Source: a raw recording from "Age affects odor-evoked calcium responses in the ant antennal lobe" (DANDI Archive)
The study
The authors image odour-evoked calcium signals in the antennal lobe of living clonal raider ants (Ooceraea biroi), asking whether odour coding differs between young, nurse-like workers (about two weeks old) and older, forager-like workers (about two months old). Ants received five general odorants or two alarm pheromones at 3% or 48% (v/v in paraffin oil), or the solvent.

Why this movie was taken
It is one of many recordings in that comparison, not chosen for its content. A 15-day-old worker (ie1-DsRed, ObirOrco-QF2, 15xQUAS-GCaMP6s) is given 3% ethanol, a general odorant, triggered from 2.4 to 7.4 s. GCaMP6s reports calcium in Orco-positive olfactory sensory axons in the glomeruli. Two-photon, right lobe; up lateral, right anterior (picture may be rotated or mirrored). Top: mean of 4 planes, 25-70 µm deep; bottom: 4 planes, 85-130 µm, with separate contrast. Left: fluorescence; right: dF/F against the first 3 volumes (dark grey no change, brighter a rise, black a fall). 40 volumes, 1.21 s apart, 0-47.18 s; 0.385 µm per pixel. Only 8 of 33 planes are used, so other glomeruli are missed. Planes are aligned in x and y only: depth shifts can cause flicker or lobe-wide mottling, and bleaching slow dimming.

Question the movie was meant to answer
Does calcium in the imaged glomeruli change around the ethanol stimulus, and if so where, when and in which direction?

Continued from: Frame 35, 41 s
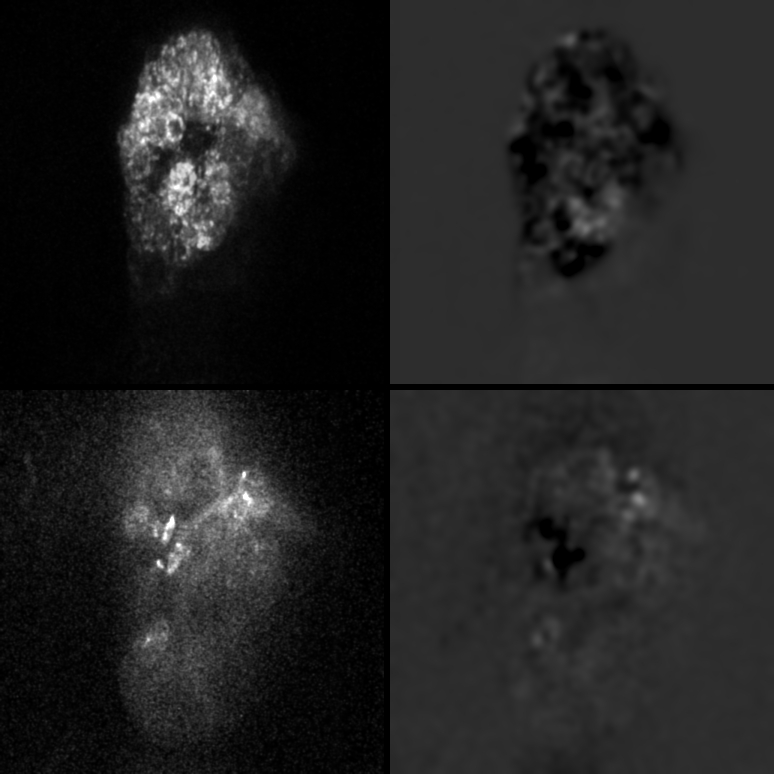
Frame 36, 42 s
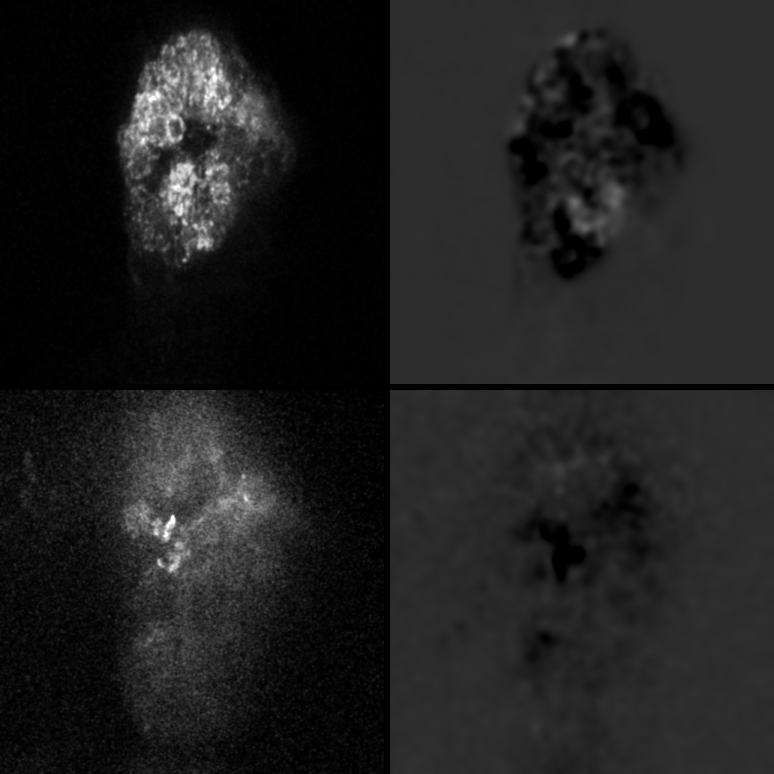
The deep sensory axons lose their shared brightening within one volume, so it was a brief event. The anterior end of the oblique strand and the faint medial patch both swing from gain to about 20-30% below baseline, and their bright points and fine structure lose contrast at the same time. After a calcium burst, GCaMP6s should leave a fading tail, and calcium decay alone would not blur the anatomy, whereas axons slipping out of the plane would do both. This makes movement the likelier cause of the 41 s change.

In the shallow planes, the far anterior loss widens into a ring, as it did at 28 s, but the anteromedial gain persists, with its strongest part now about 15 µm closer to the anterior margin. Because that gain survives the deep reversal, weak spontaneous firing there remains possible, though a shifting peak fits a tilt better than one active glomerulus. The deficits at the medial deep spots and medial tip continue. About 35 s after the trigger ended, none of this points to ethanol.

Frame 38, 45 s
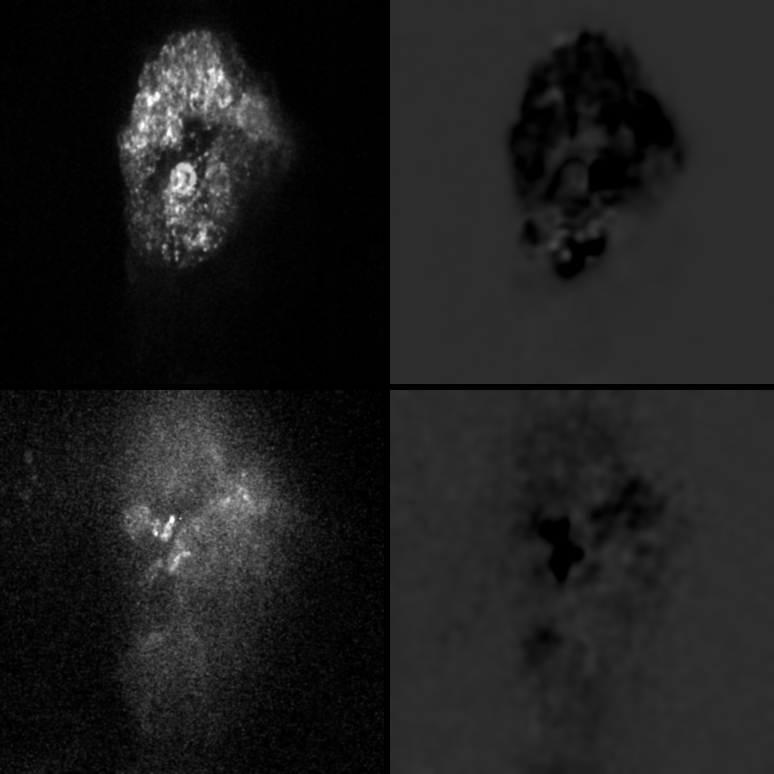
The shallow antennal lobe jumps back at 45 s, for one volume, to nearly the anatomy it showed at 7-15 s, and its signal is then the lowest so far. The posterior rounded glomerulus shrinks to a compact ring with a bright centre, the small ring-shaped profile beside the axon-poor core disappears, a row of puncta runs beside the core, and beaded axons reappear at the medial end, all features of those early volumes. At this matched depth the axons are still about 11-16% dimmer than they were then. Bleaching is the simplest reason, although a lower resting calcium cannot be told from it here. Much of the widespread loss across the lateral cluster and around the rounded glomeruli is therefore dimming plus the mismatch with baseline, not sudden broad inhibition, which would not restore an earlier anatomy.

The anteromedial gain that persisted at 42 s is gone by 44 s without a clear fading tail, weakening the case for spontaneous firing. Deep in the lobe, the strand's fork sharpens at 44 s and dims at 45 s, while the loss at the medial deep spots persists, so the deep planes show no clear return. Nearly 38 s after the trigger ended, this is not a credible ethanol response.

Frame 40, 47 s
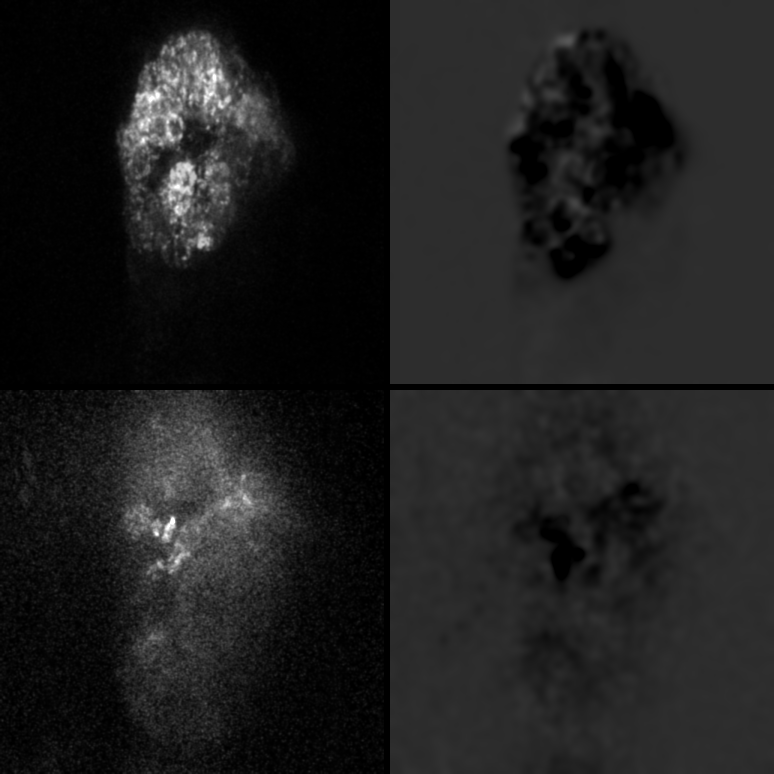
The shallow lobe slips back into its offset position by 46-47 s, so the 45 s change was one brief excursion toward the earlier depth. The small ring-shaped profile beside the axon-poor core is back, the puncta around the core are largely gone, and the posterior rounded glomerulus grows from a compact ring into a larger, granular profile, all as before 45 s. The loss breaks into patches smaller than many glomeruli, but the lobe as a whole scarcely brightens and ends about 19% below baseline. The far anterior loss opens into a ring at 46 s and refills at 47 s, while deficits at the medial tip and medial deep spots persist. A lasting offset together with bleaching probably explains these, although reduced calcium cannot be excluded.

The movie ends about 40 s after the trigger without a convincing ethanol-linked rise or fall in any imaged glomerulus. Dilute ethanol may have recruited few receptors here, but movement could hide a weak response, and glomeruli outside these planes were not tested.

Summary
Orco-positive sensory neurons carry odour signals from the antenna to axon terminals in the glomeruli, where spikes admit calcium and raise GCaMP6s fluorescence. This lobe showed dense axons around an axon-poor core, two rounded glomeruli medial to it, and a deeper oblique strand, probably an axon bundle, with intense spots near its posterior end.

Before the trigger (0-2 s), signals already changed along tissue edges. During ethanol (2.4-7.4 s), no imaged glomerulus showed a sustained rise. Anteromedial tissue brightened at 6 s for one volume, and again at 12 s, 21 s, 25-27 s and 41-42 s. Far anterior loss came and went. The shallow axons dimmed gradually, to about 19% below baseline, while the lobe drifted from its starting depth, mostly after 15 s, into an offset position held from about 29 s. Deficits at the medial tip, from 13 s, and at the medial deep spots, from about 22 s, eased at times but never cleared. At 41 s the deep strand and the tissue around it brightened for one volume. At 45 s the shallow anatomy briefly returned to its 7-15 s state, yet stayed 11-16% dimmer than then, which points to bleaching; by 46-47 s it was back in the offset position. Movement plus bleaching probably caused most of what changed.

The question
The movie answers partly: I found no convincing ethanol-linked calcium rise or fall in the imaged glomeruli. From 2 to 8 s, changes followed edges and reversed between volumes instead of filling a glomerulus and persisting. The strongest candidate by timing is the anteromedial gain at 6 s, about 25% and during the stimulus, but it spread beyond the glomeruli and fell to about 16% below baseline one volume later. The similar gain at 12 s came about 5 s after the trigger ended, was crossed by fine bands and vanished at 13 s. Gains of the same size in the same tissue recurred long after the odour. The far anterior loss appeared before odour could plausibly act, at 2 s, and repeatedly weakened and returned, so it is poor evidence for inhibition. The slow dimming is not evidence for it either; another ethanol trial in this ant dimmed by a similar amount. Later changes (21-27, 41, 45 s) were not time-locked. Movement could hide a weak response, unimaged glomeruli were missed, and one trial cannot establish insensitivity.

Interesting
1. The posterior rounded glomerulus alternates between ring and filled profiles (ring at 18-19 s, filled at 21 s, compact ring at 45 s), in step with the depth of the whole lobe. Sensory axons may occupy an outer shell, leaving the interior to other neurites; in honeybees, stained sensory axons keep mainly to the outer regions of glomeruli (PMC4148592). Confidence is high that depth sets the profile, low for this layering, because the compact ring has a bright centre. High-resolution stacks with projection-neuron and synapse labels would test it.

2. The anteromedial tissue brightens repeatedly, at 6, 12, 21, 25-27 and 41-42 s. Spontaneous firing is possible, but movement is more likely, so confidence in activity is low. Fast volumetric imaging with a calcium-insensitive marker in the same axons, without odour, would separate them.

3. Deep intense spots lie near the oblique strand, which sharpens into a fork. They could be tightly bundled axons or varicosities where a sensory tract divides. Confidence is moderate for a bundle and low for the spots, which might be autofluorescent. Antennal-nerve tracing and spectral imaging, with reporter-free ants as controls, would help.

